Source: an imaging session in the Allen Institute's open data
# A layered patch of visual cortex that fades at its core

For half an hour, this patch of mouse primary visual cortex showed a finely layered response to moving stripes. At one depth, nearly half of the driven neurons preferred fast motion. About 60 µm lower, fast motion suppressed two thirds of all neurons. Then the same stripes were shown again, and much of the patch barely answered. Neurons at its core, quiet from the start, lost 95% of their large calcium events, while those near the surface lost half. Meanwhile 51 neurons, one after another, filled with calcium for minutes at a time.

The likeliest reading is that the tissue was being injured during the recording, perhaps by the imaging light. That is an inference from one session in one mouse. This account begins with the failure and then describes the circuit while it still largely worked.

## The circuit and the experiment

Primary visual cortex receives the eye's signals through the thalamus. They arrive mainly in layer 4 and pass up to layers 2 and 3, where most neurons fire rarely and prefer edges of one orientation. Local inhibitory cells limit that firing, and running amplifies it.

The mouse, a female nearly seven months old, made the calcium indicator jGCaMP8s in excitatory and inhibitory neurons alike. The indicator brightens when a cell fires. It was tethered to ribosomes, which confines it largely to cell bodies (Grødem and colleagues, 2023). A two-photon microscope followed 2,555 neurons in eight stacked planes, each 400 µm wide, about 11 times a second.

The planes lay at nominal depths of 34 to 275 µm. Cell bodies were about 11 µm across from 77 to 174 µm, 10 µm at 205 and 231 µm, and 12 µm in the lowest plane. This resembles the passage from layer 2/3 through layer 4 to the top of layer 5. But those layers usually lie deeper, and the smallest bodies lay in the ailing centre, so layer names here are guesses.

The mouse had no task and ran on a disc during 54% of trials. Striped gratings drifted in eight directions for two seconds each, separated by one second of grey. One 14-minute block varied contrast from 5 to 80%, and the next varied drift rate from 1 to 15 cycles per second (Hz). After six minutes of grey, both blocks were repeated. The listed stimulus times were one second late; the screen's own timing signal and the neurons agreed on the true onsets.

Responses below are percentages of resting fluorescence. An "event" is a brief rise of at least 50% that stands clear of the noise, probably a burst of spikes.

## The core of the patch goes quiet

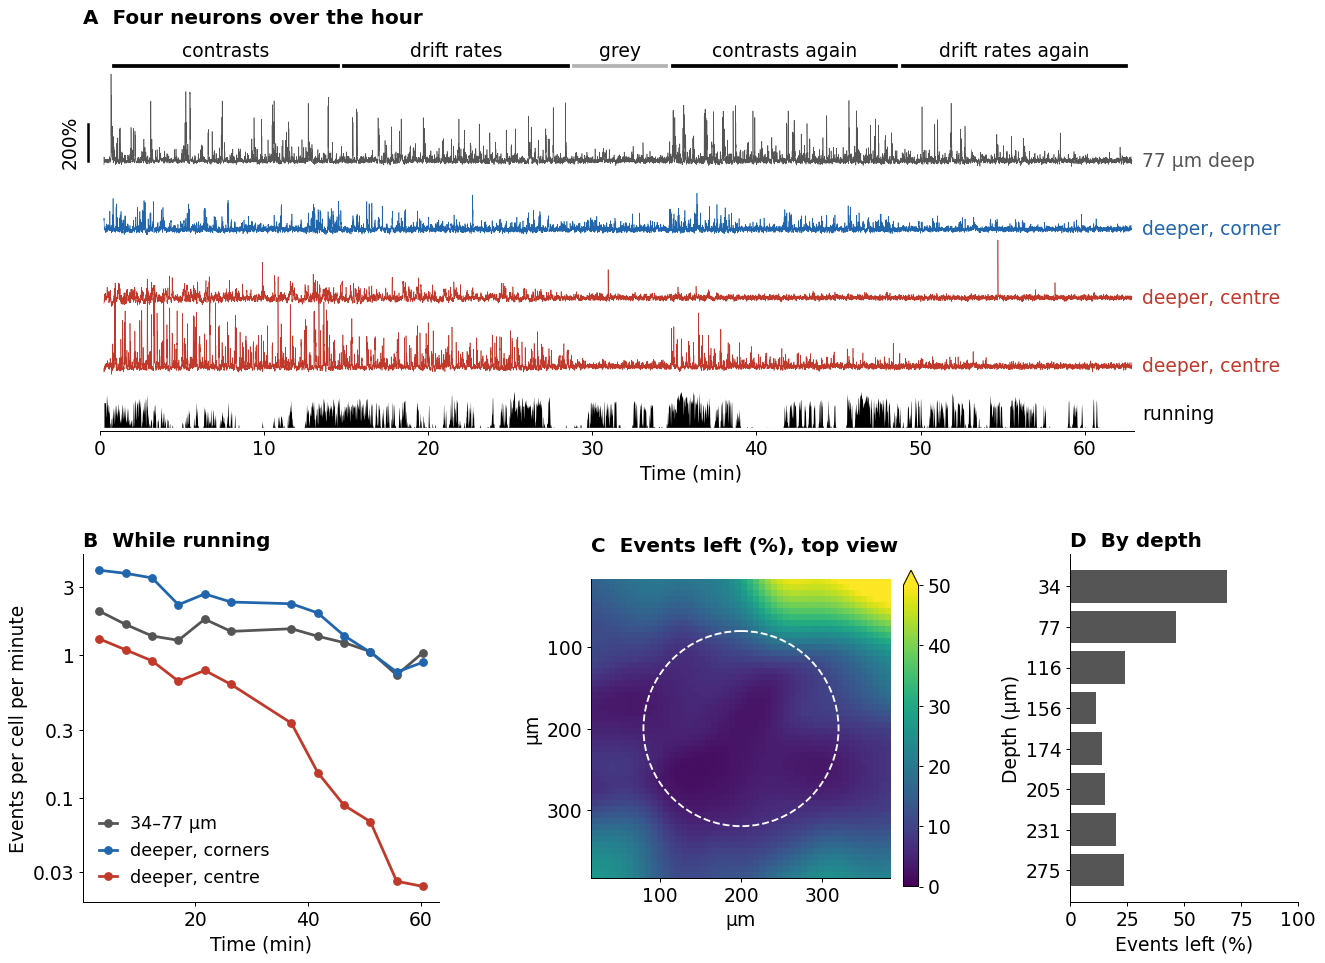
The two drift-rate blocks showed the same gratings 34 minutes apart, and "events left" in the figure compares the second with the first. The core, meaning the 516 neurons at 116 µm or deeper and within 120 µm of the centre, kept 5% of its events. Neurons at the same depths in the corners kept 26%: 43% in one corner and under 20% in the other three. The top two planes kept 50%, but only about a third at their centre. Of 153 core neurons with at least five events in the early block, 72% had none in the late one.

The loss built up gradually. In the repeated contrast block, the top planes still had 84% of their original events while the core was already down to 18%.

The core also lost most of its information about the stimulus. Between the drift-rate blocks, the share of its neurons that distinguished directions fell from 39% to 3%, where chance gives 1%. Its joint activity identified the direction on 90% of held-out trials early and 19% late, against 12.5% for guessing. The corners fell only from 94% to 68%. Survivors mostly kept their preferences: 79% of neurons tuned in both blocks favoured the same axis of motion.

Counting only large events exaggerates the collapse somewhat. The direction-dependent part of the response, small signals included, fell to 13% of its early size in the core, 32% in the corners and 35% near the surface. No region escaped.

Ordinary explanations do not fit this shape. The mouse ran somewhat less at the end, but during running alone the core kept 7% of its events and the corners 38%. Drowsiness or a closing eye should not single out the middle of a field less than half a millimetre wide. Adaptation should ease with rest, yet the core's decline continued across the six minutes of grey. The focus moved by 6 µm at most. Resting fluorescence dimmed by about a fifth in core and corners alike, and the gap persisted among the brightest third of cells, at 6% against 29%.

A failing indicator is harder to exclude. If every signal in the deeper planes had simply shrunk, only 9% of the remaining events should have exceeded twice the detection threshold. In fact 19% did, close to the early 22%, which points to less firing. Within the core, however, the few late events were small. Both firing and the indicator's report of it may have suffered there.

## Single neurons lose control of their calcium

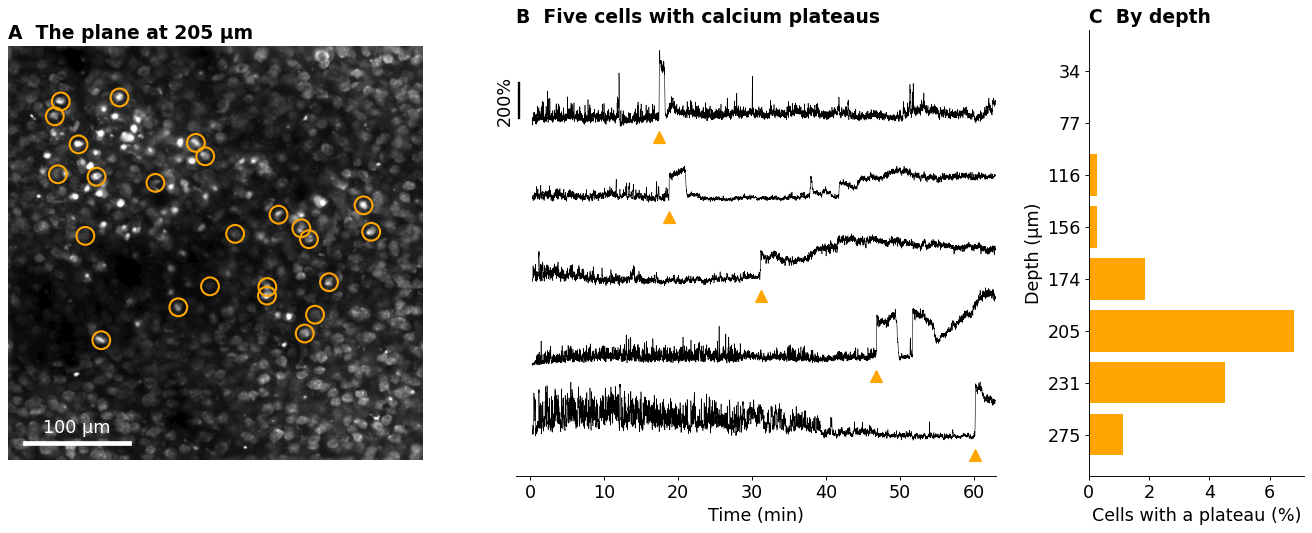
An ordinary event lasted about half a second. In 51 neurons, fluorescence instead rose at least 50% above its recent level and stayed there for 30 seconds or more. These plateaus typically began within a few seconds and reached 2.4 times the earlier level. The first episode lasted a median of 2.4 minutes, although the end of the recording cut 14 of them short. The figure circles such cells in one plane and marks five onsets with triangles.

Cells failed singly. When one doubled in brightness, its neighbours within 50 µm did not change on average, which argues against a movement of the brain or a spreading wave. New cells were struck throughout the hour, 16 of them in the closing ten minutes. Some recovered and then relapsed. Of 30 that began before minute 45, 23 ended the session at least a quarter brighter than they had been.

The plateaus had a narrow home. Forty-seven of the 51 cells lay between 174 and 231 µm, and none lay in the top two planes. At those three depths, plateaus struck 10% of central neurons and 1% of corner neurons.

They also struck a particular kind of neuron. Of 33 cells whose first plateau came after the first two blocks, 30 had earlier been active on the grey screen and suppressed by fast gratings. Only 47% of equally bright neighbours behaved that way. Steady activity may make a cell vulnerable, because it costs energy and admits calcium. Alternatively, these cells were already ailing, and their steady activity was an early symptom.

In cultured neurons, an abrupt and lasting calcium rise accompanies mitochondrial failure and often precedes death. The plateaus resemble this "calcium deregulation", although nothing here shows that a cell died.

My best guess at the cause is the laser. Heat would escape most slowly from the middle of the scanned volume and most readily near the window, which matches the pattern of fading. Continuous illumination at this wavelength damages mouse cortex above about 250 mW (Podgorski and Ranganathan, 2016). But the power here is known only as an instrument setting, and temperature was not measured.

Some damage also seems to predate the session. The core, which lay partly in the shadow of surface blood vessels, had only about 30% of the corners' event rate in the first five minutes. In the first minute, one sector at 174 to 231 µm already held 24 unusually bright bodies, none of them tuned to direction. Many appear as small, filled spots at the upper left of the image. Earlier imaging, poor local blood supply or long exposure to the indicator could all have contributed.

## A thin sheet of neurons prefers fast motion

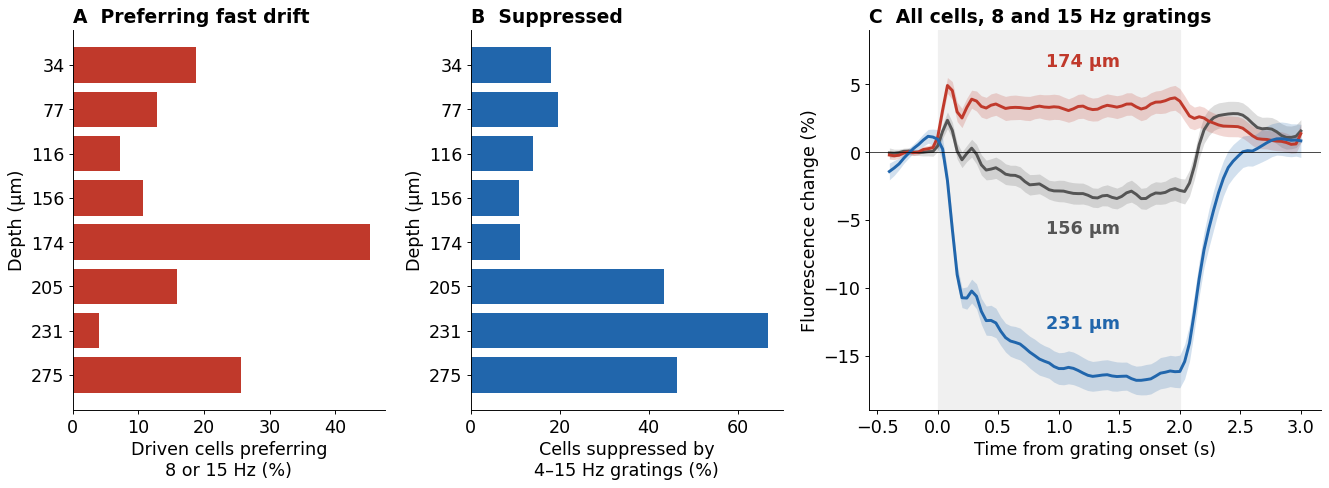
The remaining findings come from the first 28 minutes unless stated otherwise. The decline had begun by then, but the population still identified direction on 94% of trials.

Most driven neurons, those with a clear positive response to particular gratings, preferred drift of 1 or 2 Hz. The plane at 174 µm was the exception. There, 101 of 223 driven neurons, or 45%, responded best at 8 or 15 Hz. The share was 11% one plane above, 16% one plane below and 4% at 231 µm. It rose again to 26% in the lowest plane. Of all eight planes, only the one at 174 µm brightened on average during the fastest gratings, and this held whether the mouse ran or sat still.

Fast-preferring cells were sharply selective. On trials not used to pick them, they brightened by 58% at 15 Hz and by 14% at 1 Hz. At their best rate they gave 68% for the preferred direction and about 2% at right angles to it. A general response to flicker, or stray light from the screen, would lack that selectivity.

The sheet extended across the field, making up 52% of driven cells in the centre and 41% in the corners. It was equally clear without subtracting background fluorescence. Leakage between planes would blur such a boundary rather than create one.

The sheet was still visible in the weakened final block, at 34% against 10% above and 5% below. Of its 29 fast-preferring cells that still responded, 17 again peaked at 8 or 15 Hz. Fast-preferring cells at other depths rarely did.

The mouse's visual thalamus is known to favour faster drift than its cortex does. A plausible guess is that these cells, near the presumed border of layers 3 and 4, receive a fast thalamic input that their neighbours lack or filter out. With a single plane through the sheet, its thickness can only be bounded, at roughly 50 to 60 µm or less.

## Just below, fast gratings turn neurons down

Gratings at 4 to 15 Hz reliably lowered fluorescence by at least 5% in 709 neurons, 28% of the total. In the upper five planes, 11 to 20% of cells were suppressed. The share jumped to 43% at 205 µm, 67% at 231 µm and 46% at 275 µm. Some dips were just the decay of earlier activity. Counting only cells that also fell 5% below their level on blank trials left 6 to 11% in the upper planes, and 40%, 62% and 29% in the lower three.

The suppressed neurons at 231 µm were steadily active on grey. Their level between gratings matched their level during blank trials and early in the long grey period. Their dip deepened with drift rate, from 7% at 1 Hz through 17% at 4 Hz to 24% at 15 Hz. It was half complete 0.16 seconds after a fast grating appeared, and half reversed 0.19 seconds after it vanished. A third of these cells were also excited by some slow grating, so the same neuron could signal in both directions.

The dip was about the same during running and stillness. With all of the surrounding glow subtracted, 64% of the plane remained suppressed. Bright, inert bodies nearby dimmed by only about 1%, so the tissue was not simply darkening. Suppression was also more common in the healthier corners than in the centre, 71% against 56%, which argues against injury as its sole cause. It too faded with time: the whole plane's dip at 15 Hz shrank from 15% to 3% in the final block.

Feedforward inhibition is one likely mechanism. Fast-spiking inhibitory cells follow rapid thalamic input well, so a fast grating could deliver more inhibition than excitation to cells that prefer slow motion. A withdrawal of steady thalamic drive would look similar, and this recording cannot separate the two.

## Running amplifies responses at every depth

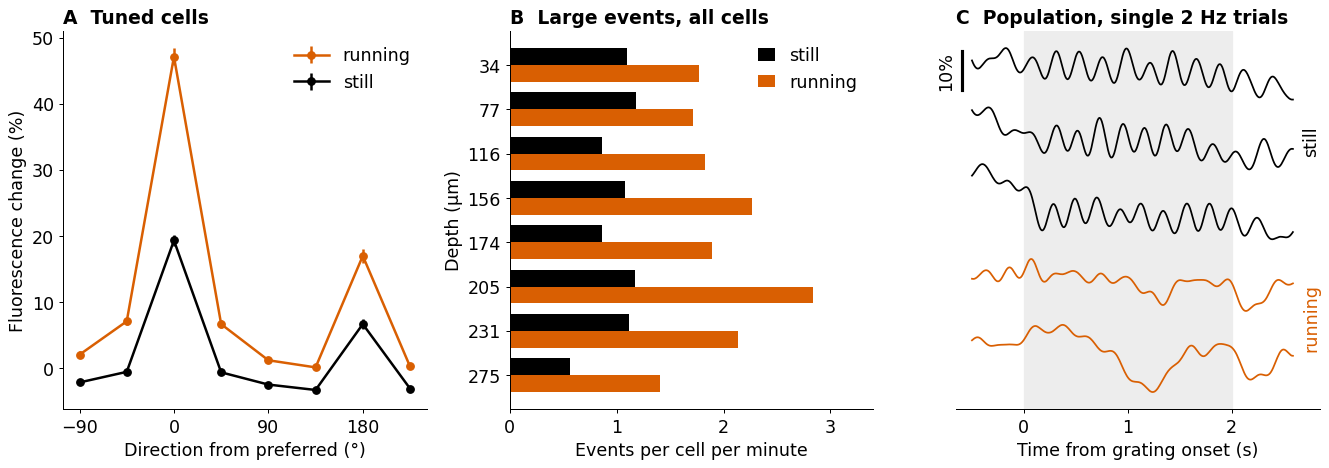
Among 737 direction-tuned neurons, running raised the response to the preferred slow grating from 19% to 46%, a factor of 2.4. The response grew in 93% of these cells. Responses at right angles moved only from about −2% to +2%, so the effect was mostly a multiplication. The factor lay between about two and three at every depth.

Across all cells, large events also became more frequent in every plane, by about 1.5 times in the top two and 1.9 to 2.5 times below. Average fluorescence rose with running in half of the neurons at 205 µm but in only 8% at 77 µm, where about 40% dimmed slightly.

Much of that dimming is probably optical. It also affected over a third of the cells that never produced an event, and it clustered along the shadow of a surface vessel. Changes in blood volume are known to alter fluorescence in this way (Yogesh and colleagues, 2025).

The amplification may come from stronger thalamic drive and from the neuromodulators released during arousal, which was not separated from running here. A simple release from inhibition is less likely, because running recruits several classes of inhibitory cell as well as excitatory ones (Pakan and colleagues, 2016).

## In stillness, strong gratings start a rhythm

When the mouse was still, strong gratings sometimes set the population pulsing at about 4.6 Hz. This happened on 27% of 132 still trials at 40 or 80% contrast, at a strength reached on only 1% of running trials. The right panel above shows the strongest examples of each state for one drift rate.

The rhythm did not copy the stimulus. As drift rose eightfold, from 1 to 8 Hz, the pulsing rose only from 4.2 to 5.4 Hz, though each estimate rests on few trials. The fastest gratings hardly ever started it. Familiar stimuli are known to evoke rhythms near 5 Hz in awake mice (Gao and colleagues, 2021). One possible source is a loop between cortex and thalamus that resonates when arousal is low. In the final block the rhythm appeared on just one of 131 still trials, either because it had stopped or because the weakened cells no longer revealed it.

## Large events are rare, and faint gratings favour one direction

Even early on, the median neuron produced only 0.6 events a minute. The busiest tenth of cells supplied 46% of all events, and 16% of cells produced none in 28 minutes. The median event roughly doubled a cell's fluorescence. During an average grating, 4.7% of neurons had an event, compared with 2.9% during a blank. Sharp tuning probably keeps these numbers low, and isolated spikes would have escaped the count. The ailing core lowers them further: the median corner neuron produced 1.5 events a minute, and the median core neuron fewer than 0.1.

Of 1,148 neurons driven in the contrast block, 23% responded best at only 5 or 10% contrast. Among these, 36% preferred one direction, front-to-back by the protocol's usual convention, compared with 8% of cells that preferred strong contrast. Those leaned instead toward a neighbouring oblique direction, which 29% preferred. The front-to-back bias returned in the repeated block during running, although the individual cells' preference for faintness largely did not.

Millman and colleagues (2020) found the same bias and linked it to VIP interneurons, which release other cells from inhibition. They found faint-preferring cells mainly in layer 2/3. Here such cells were at least as common at 231 µm as at 77 µm, 31% against 22%, but 86% of the deep ones were also suppressed by strong, fast gratings. Their preference may partly reflect that suppression.

## What to take from this patch

Depth mattered on a scale of a few cell diameters: it predicted whether fast motion excited a neuron or suppressed it. Running, by contrast, amplified responses at every depth. The steadily active, suppressible neurons were also the ones most likely to lose control of their calcium. Whether the layering is typical needs confirmation in healthy tissue. The late weakening in this session should not be taken as evidence of habituation or learning.

